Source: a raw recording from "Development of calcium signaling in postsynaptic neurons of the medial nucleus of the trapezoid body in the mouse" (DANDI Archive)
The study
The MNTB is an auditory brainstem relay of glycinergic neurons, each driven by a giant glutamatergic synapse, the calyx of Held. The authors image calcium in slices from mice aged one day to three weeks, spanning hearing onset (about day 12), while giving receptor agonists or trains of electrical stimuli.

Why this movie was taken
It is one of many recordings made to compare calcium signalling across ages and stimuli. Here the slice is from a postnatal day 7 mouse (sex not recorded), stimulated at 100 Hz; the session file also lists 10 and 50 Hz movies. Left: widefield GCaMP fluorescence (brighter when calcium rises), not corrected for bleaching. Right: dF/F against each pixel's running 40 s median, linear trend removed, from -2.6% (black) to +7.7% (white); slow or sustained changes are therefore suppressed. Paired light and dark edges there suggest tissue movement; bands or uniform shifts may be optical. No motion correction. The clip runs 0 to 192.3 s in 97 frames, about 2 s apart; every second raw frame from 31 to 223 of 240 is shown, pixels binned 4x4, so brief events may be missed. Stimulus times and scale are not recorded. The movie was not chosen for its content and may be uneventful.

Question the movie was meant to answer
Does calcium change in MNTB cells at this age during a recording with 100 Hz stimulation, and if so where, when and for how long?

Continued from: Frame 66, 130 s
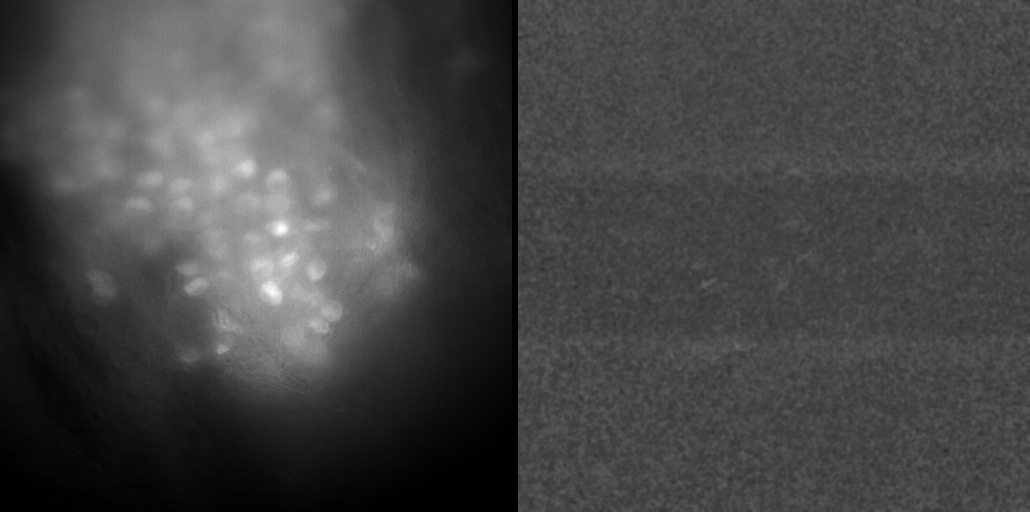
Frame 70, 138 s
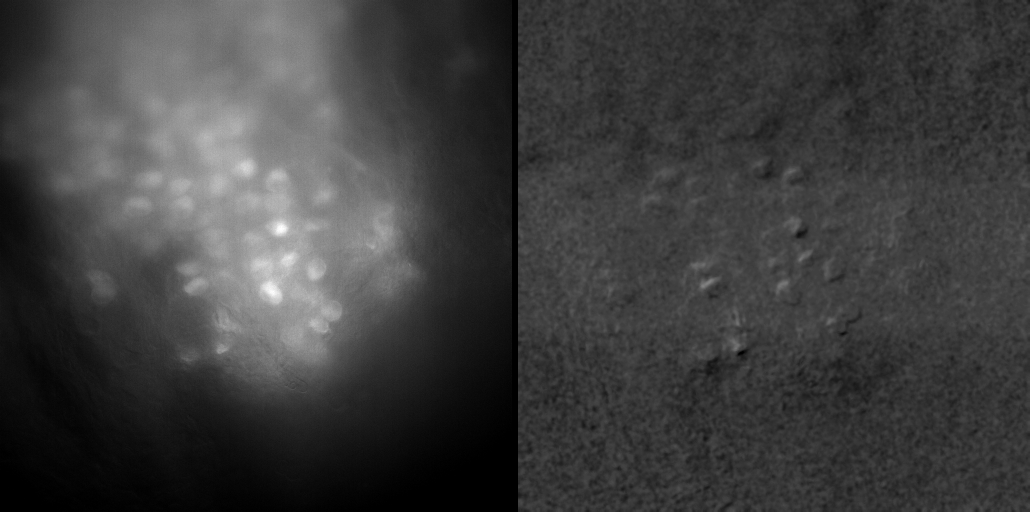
The MNTB neurons show no new calcium rise that can be separated from movement, as the slice drifts slowly in one direction. One soma, at the upper edge of the sharp cluster, still sits about 4% above its surroundings compared with before the 92 s response. The light flecks on lower somata at 130 s strengthen at 132 s, mostly without dark partners, so a small calcium rise was briefly possible. By 134 s many have gained a dark edge on the flank nearer the fibrous tissue below the cluster, and this relief deepens steadily to 138 s. Calcium entry should fill the cytoplasm; here, sharp somata share one polarity, opposite to that at 80 s. The flecks fit the same slow drift, under way since about 118 s and now carrying the cells past their median position.

The broad brightening at 136 s reaches cell-free tissue and is gone by 138 s, repeating the earlier optical pattern. The deeper cells that lit up at 94 s show only soft, mixed relief at 138 s, giving no support for a repeated response to a 100 Hz train.

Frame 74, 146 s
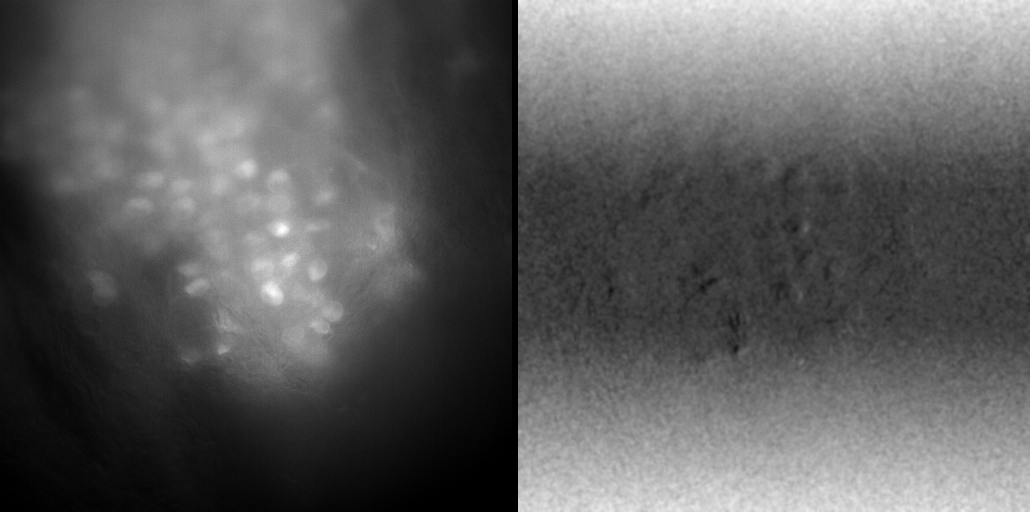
Most MNTB neurons stay at their calcium baseline as the slice's drift peaks and then reverses. Somatic edges are as strong at 140 s as at 138 s, now with fine relief in the fibrous tissue beside the nucleus, and weaken at 142 s. By 144 s the sharp somata nearly merge with their surroundings in dF/F, leaving no new whole-soma signal. The soma at the upper edge of the cluster is still brighter than before 92 s, but its excess over its surroundings has slipped from about 4% to just over 3%, so clearance may be slowly gaining on entry. At 146 s weak edges return with a different orientation: the brightest soma is dark on the flank that was light at 138 s. A few lower cells are mostly dark, which slight tilt or defocus explains better than calcium extrusion, since no rise came first.

The strong brightening above and below at 146 s reaches cell-free tissue and spares the middle zone, repeating the optical pattern of 76 and 118 s. It picks out no individual deeper somata as at 94 s, so it neither marks nor supports a second response to a 100 Hz train, though it could hide a small one in those cells.

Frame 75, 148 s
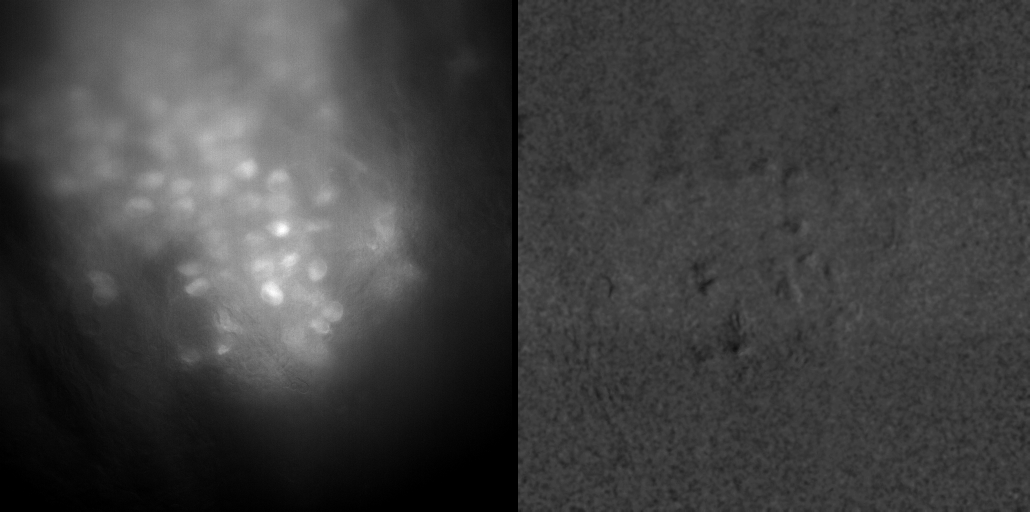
Apart from the one soma still raised since the 92 to 94 s response, the MNTB neurons remain at their calcium baseline, and the deeper group that lit up at 94 s can be judged again. The glow that could have hidden a small response there at 146 s has gone by 148 s, and those blurred somata are level with the surrounding tissue or slightly darker, with no calcium tail. Because most of that group took about 4 s to fade, a response of similar size and duration beginning near 146 s would probably still show; a smaller or briefer one could be missed.

The slice holds nearly the same offset. The brightest soma keeps its dark and light flanks, though fainter, and neighbouring sharp somata keep similar edges. The mostly dark cells at the lower margin persist, and one beside them is now also faintly dark. Lasting unchanged as the illumination shifts, this dimming fits a small tilt or defocus better than calcium extrusion. Nothing marks a second train.

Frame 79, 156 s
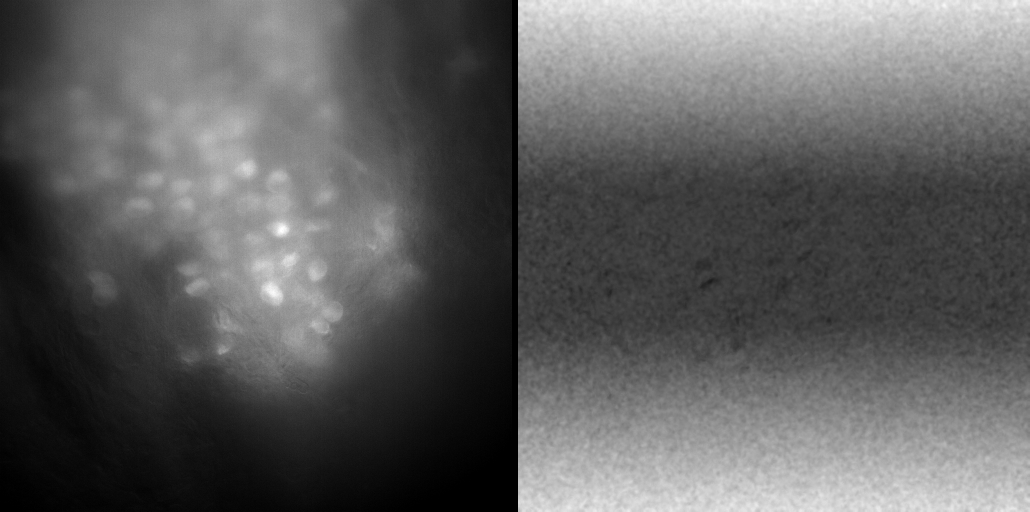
Apart from the one soma still raised about 3% over its surroundings, the MNTB neurons hold their calcium baseline. The deeper group that lit up at 94 s stays level with the surrounding tissue from 150 to 154 s, giving no sign of a repeated response to a 100 Hz train.

The slice keeps nearly the same offset until 154 s, when sharp somata still carry dark flanks, some with faint light partners, and the cells at the lower margin remain mostly dark. By 156 s nearly all of this relief has weakened together, leaving a short dark streak on one lower soma. Calcium recovering in separate cells would hardly restore all of them within one 2 s step, so the slice is probably back close to its median position and focus. This supports tilt or defocus over calcium extrusion for the dim cells.

The strong brightening above and below at 156 s again reaches cell-free tissue and picks out no somata, so it is probably optical. It could still hide a small response in the deeper cells.

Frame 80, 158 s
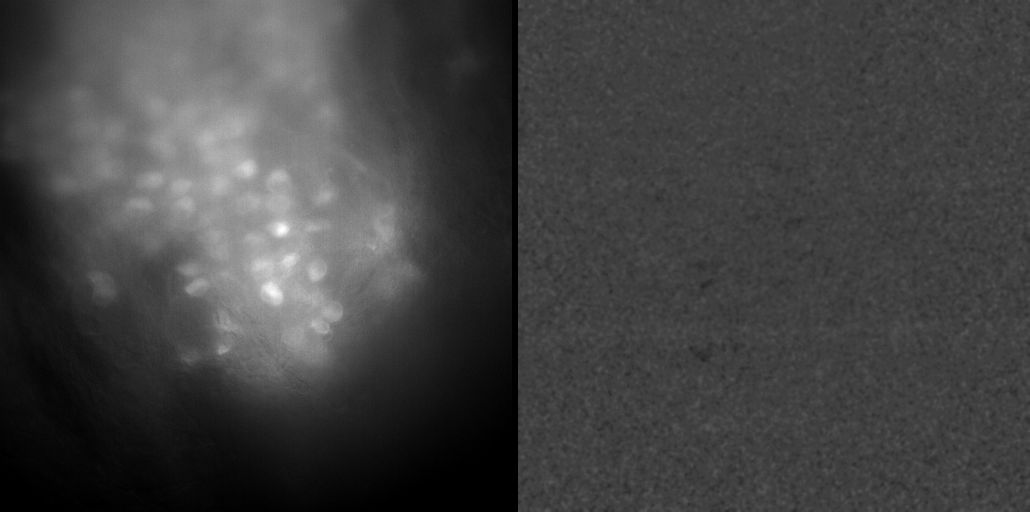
Apart from the one soma still raised since the 92 to 94 s response, the MNTB neurons remain at their calcium baseline, and the deeper group that brightened at 94 s can be judged again. The glow that might have masked it at 156 s is gone by 158 s, and those blurred somata are level with the surrounding tissue, with no calcium tail. A response like that of the deeper cells at 94 s, which took about 4 s to fade, would probably have left a trace if it had begun near 156 s; a weaker or shorter one could be missed.

The sharp somata also almost merge with their surroundings in dF/F, so the slice is still close to its median position. The dark streak beside one lower soma has faded, and a small dark patch remains at the lower margin near cells that were dim until 154 s. Leftover tilt or defocus explains this better than calcium extrusion. Nothing marks a second train.

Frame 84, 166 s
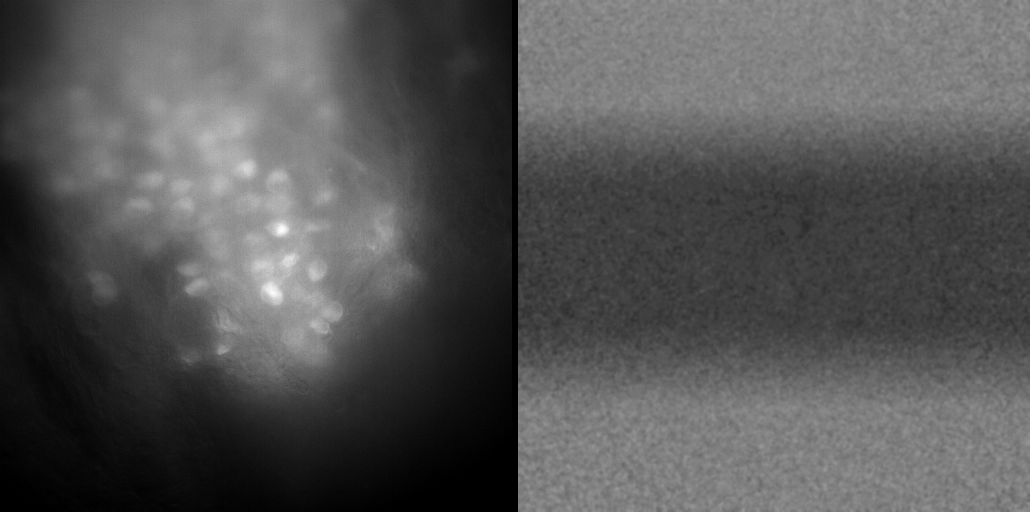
Most MNTB neurons stay at their calcium baseline through the steadiest stretch since 126 to 128 s. From 160 to 164 s the sharp somata are almost indistinguishable from surrounding tissue in dF/F, and the dark patch at the lower margin has gone by 162 s, so the slice is close to its median position and calcium entry is probably matched by clearance. The soma at the upper edge of the cluster is the exception: it is still about 3% brighter against its surroundings than before 92 s, a slow decline that dF/F cannot show. The deeper group that lit up at 94 s shows no separate signal. With so little movement, a new whole-soma response of that size should have stood out, unless it fell between sampled frames.

Tissue above and below is darker than the middle zone at 160 and 164 s, level at 162 s, then much brighter at 166 s. Labelled and cell-free areas change together, which again fits varying light or exposure, not synaptic calcium. At 166 s the glow could hide a small response in the deeper cells, while a faint dark flank on one bright soma suggests slight renewed movement. Nothing marks a second train.

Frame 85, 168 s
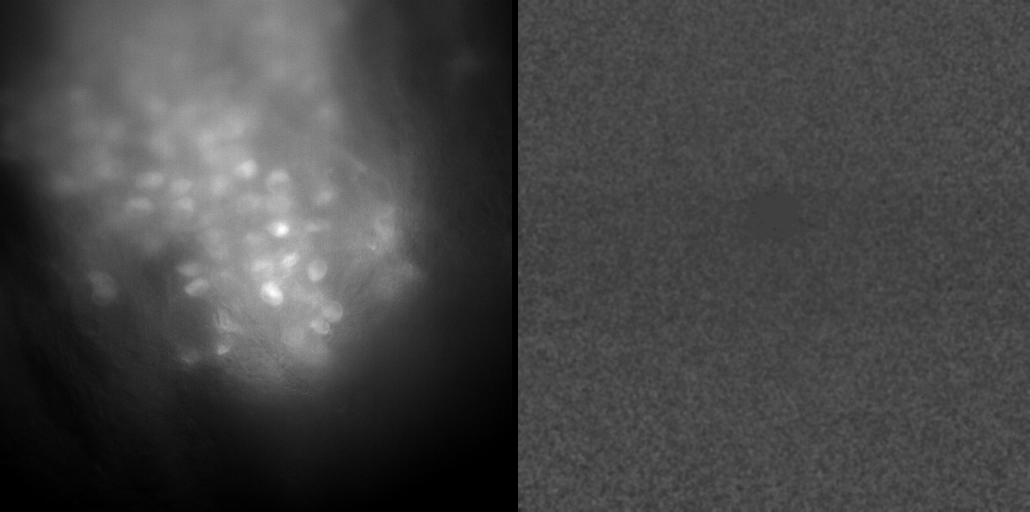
Apart from the one soma still raised about 3% over its surroundings, the MNTB neurons remain at their calcium baseline, and the deeper group that brightened at 94 s can be judged again. The glow over those cells at 166 s has gone by 168 s, leaving their blurred somata level with the surrounding tissue and no calcium tail. As at 148 and 158 s, a response like that of the deeper cells at 94 s would probably have left a trace, though a weaker or briefer one could be missed.

The sharp somata also merge with their background in dF/F. The faint dark flank seen on one bright soma at 166 s has disappeared, so any renewed movement was tiny and did not persist. A smooth patch near the middle of the cluster is wider than a single soma and sits at about zero dF/F; it probably reflects image processing, not calcium extrusion. In most cells entry and clearance still appear balanced, and nothing marks a second train.

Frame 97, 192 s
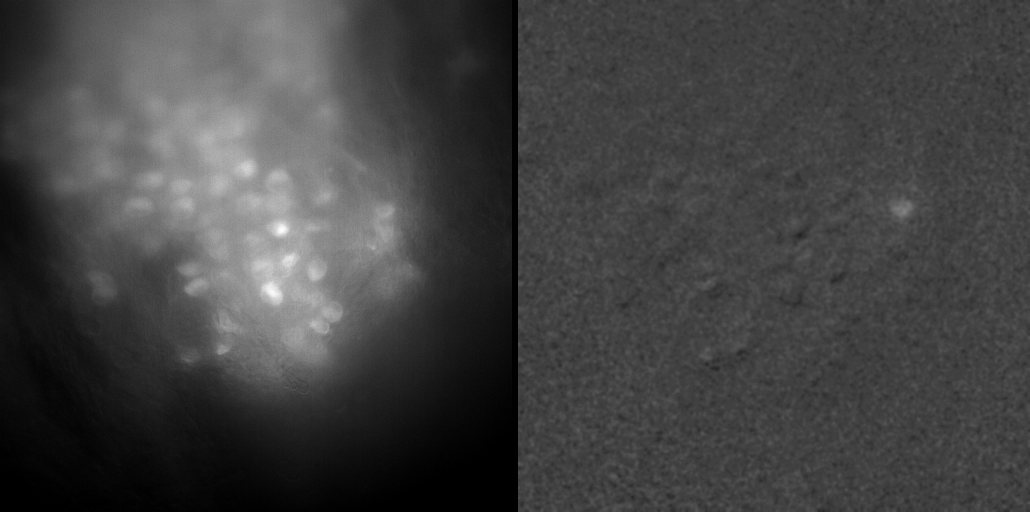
One labelled cell at the edge of the cluster, beside the fibrous tissue, now shows the largest soma-confined calcium rise of the movie. The interval is quiet to 178 s; the cell is faint at 180 s, bright throughout its rounded body from 182 s, and by 184 to 186 s nearly 6% brighter in the GCaMP image relative to its surroundings. It then stays on that plateau to 192 s. The fade in dF/F by 192 s is the running median absorbing a lasting rise, not calcium recovery. It has no dark partner, and neighbouring somata show only weak relief from a small renewed shift, so movement or lighting explains it poorly.

The rise takes about 4 to 6 s and lasts at least 12 s, far longer than one synaptic event. Continued entry, store release or failing clearance could each hold it up. This cell showed no rise at 92 to 94 s, when others responded, and no other cell joins it now, so a train is an unlikely trigger. Spontaneous activity or an unhealthy cell is likelier, and the cell's identity is unconfirmed. The soma raised since 92 to 94 s, at the cluster's upper edge, is still slowly declining, at about 2.3% above its surroundings.

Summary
MNTB principal neurons are glycinergic relay cells, each normally driven by one calyx of Held. In other work, calyceal glutamate raises their calcium through receptors and voltage-gated channels, and pumps and exchangers clear it. In this day 7 slice most labelled somata held a steady baseline, seen best at 14-26, 58, 126-128 and 160-164 s, when movement was small. The slice shifted repeatedly (0-4, 30-48, 80-118 and 142-146 s, with slow drift between), giving somata opposed dark and light edges. Broad brightening above and below the cells at 76-78, 118-120, 124, 128, 136, 146, 156 and 166 s, and beside them at 90-94 s, reached cell-free tissue and was probably optical. Two events were calcium. At 92-94 s a group of mostly deeper somata brightened together; most recovered by about 98 s, but one soma at the upper edge of the sharp cluster stayed raised to the end of the clip, and a blurred patch between sharp somata also stayed up. From 180 s a different cell at the cluster's edge rose alone and stayed high to 192 s.

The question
Yes, in some cells. At 92-94 s, with a faint start at 90 s, deeper somata rose about 1-2.5% above their surroundings and one sharper soma nearly 5%. The deeper cells recovered in about 4 s. The sharper soma stayed up for about 100 s, at 3.5-5% to 116 s and still about 2.3% at 192 s; the 40 s running median hides this in dF/F, though slow focus drift may add to it. Most sharp, lower somata did not respond clearly. Stimulus times are not recorded, but three other stimulated slices show similar patchy brightening between 92 and 102 s, so this is probably the response to the 100 Hz train. The second rise, in one cell from 180 s to beyond 192 s, reached nearly 6% and did not recover; it is probably not tied to the train. Responses under 2 s, slow changes shared by the whole field, and anything before this clip could be missed.

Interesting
First, the same event left most responders within seconds but loaded one soma for over a minute. It could have lost calcium control, kept firing, or released stores. I am fairly sure of the rise, and moderately sure of its full duration. Repeated timed trains with glutamate receptor or calcium channel blockers added after the rise, store depletion, and viability staining would separate these.

Second, the response favoured deeper, blurred somata and spared most sharp ones. Deeper cells might keep more intact calyces than cells near the cut surface, or the train may have reached only one part of the nucleus. My confidence is moderate that the pattern is real and low for its cause. Two-photon imaging at several depths, with axon tracing, would test this.

Third, the late rise stayed within one cell that had not responded at 92-94 s. Spontaneous activity, store release or a damaged cell could explain it. I am sure of the rise, but not of its cause or the cell's identity. Staining for a principal-cell marker and viability would help.

Fourth, some somata glow throughout while others show a dim centre. This could mean GCaMP entering the nuclei of stressed cells, or simply different focus or expression. My confidence is low to moderate. Nuclear and viability dyes, with optical sectioning, would tell.

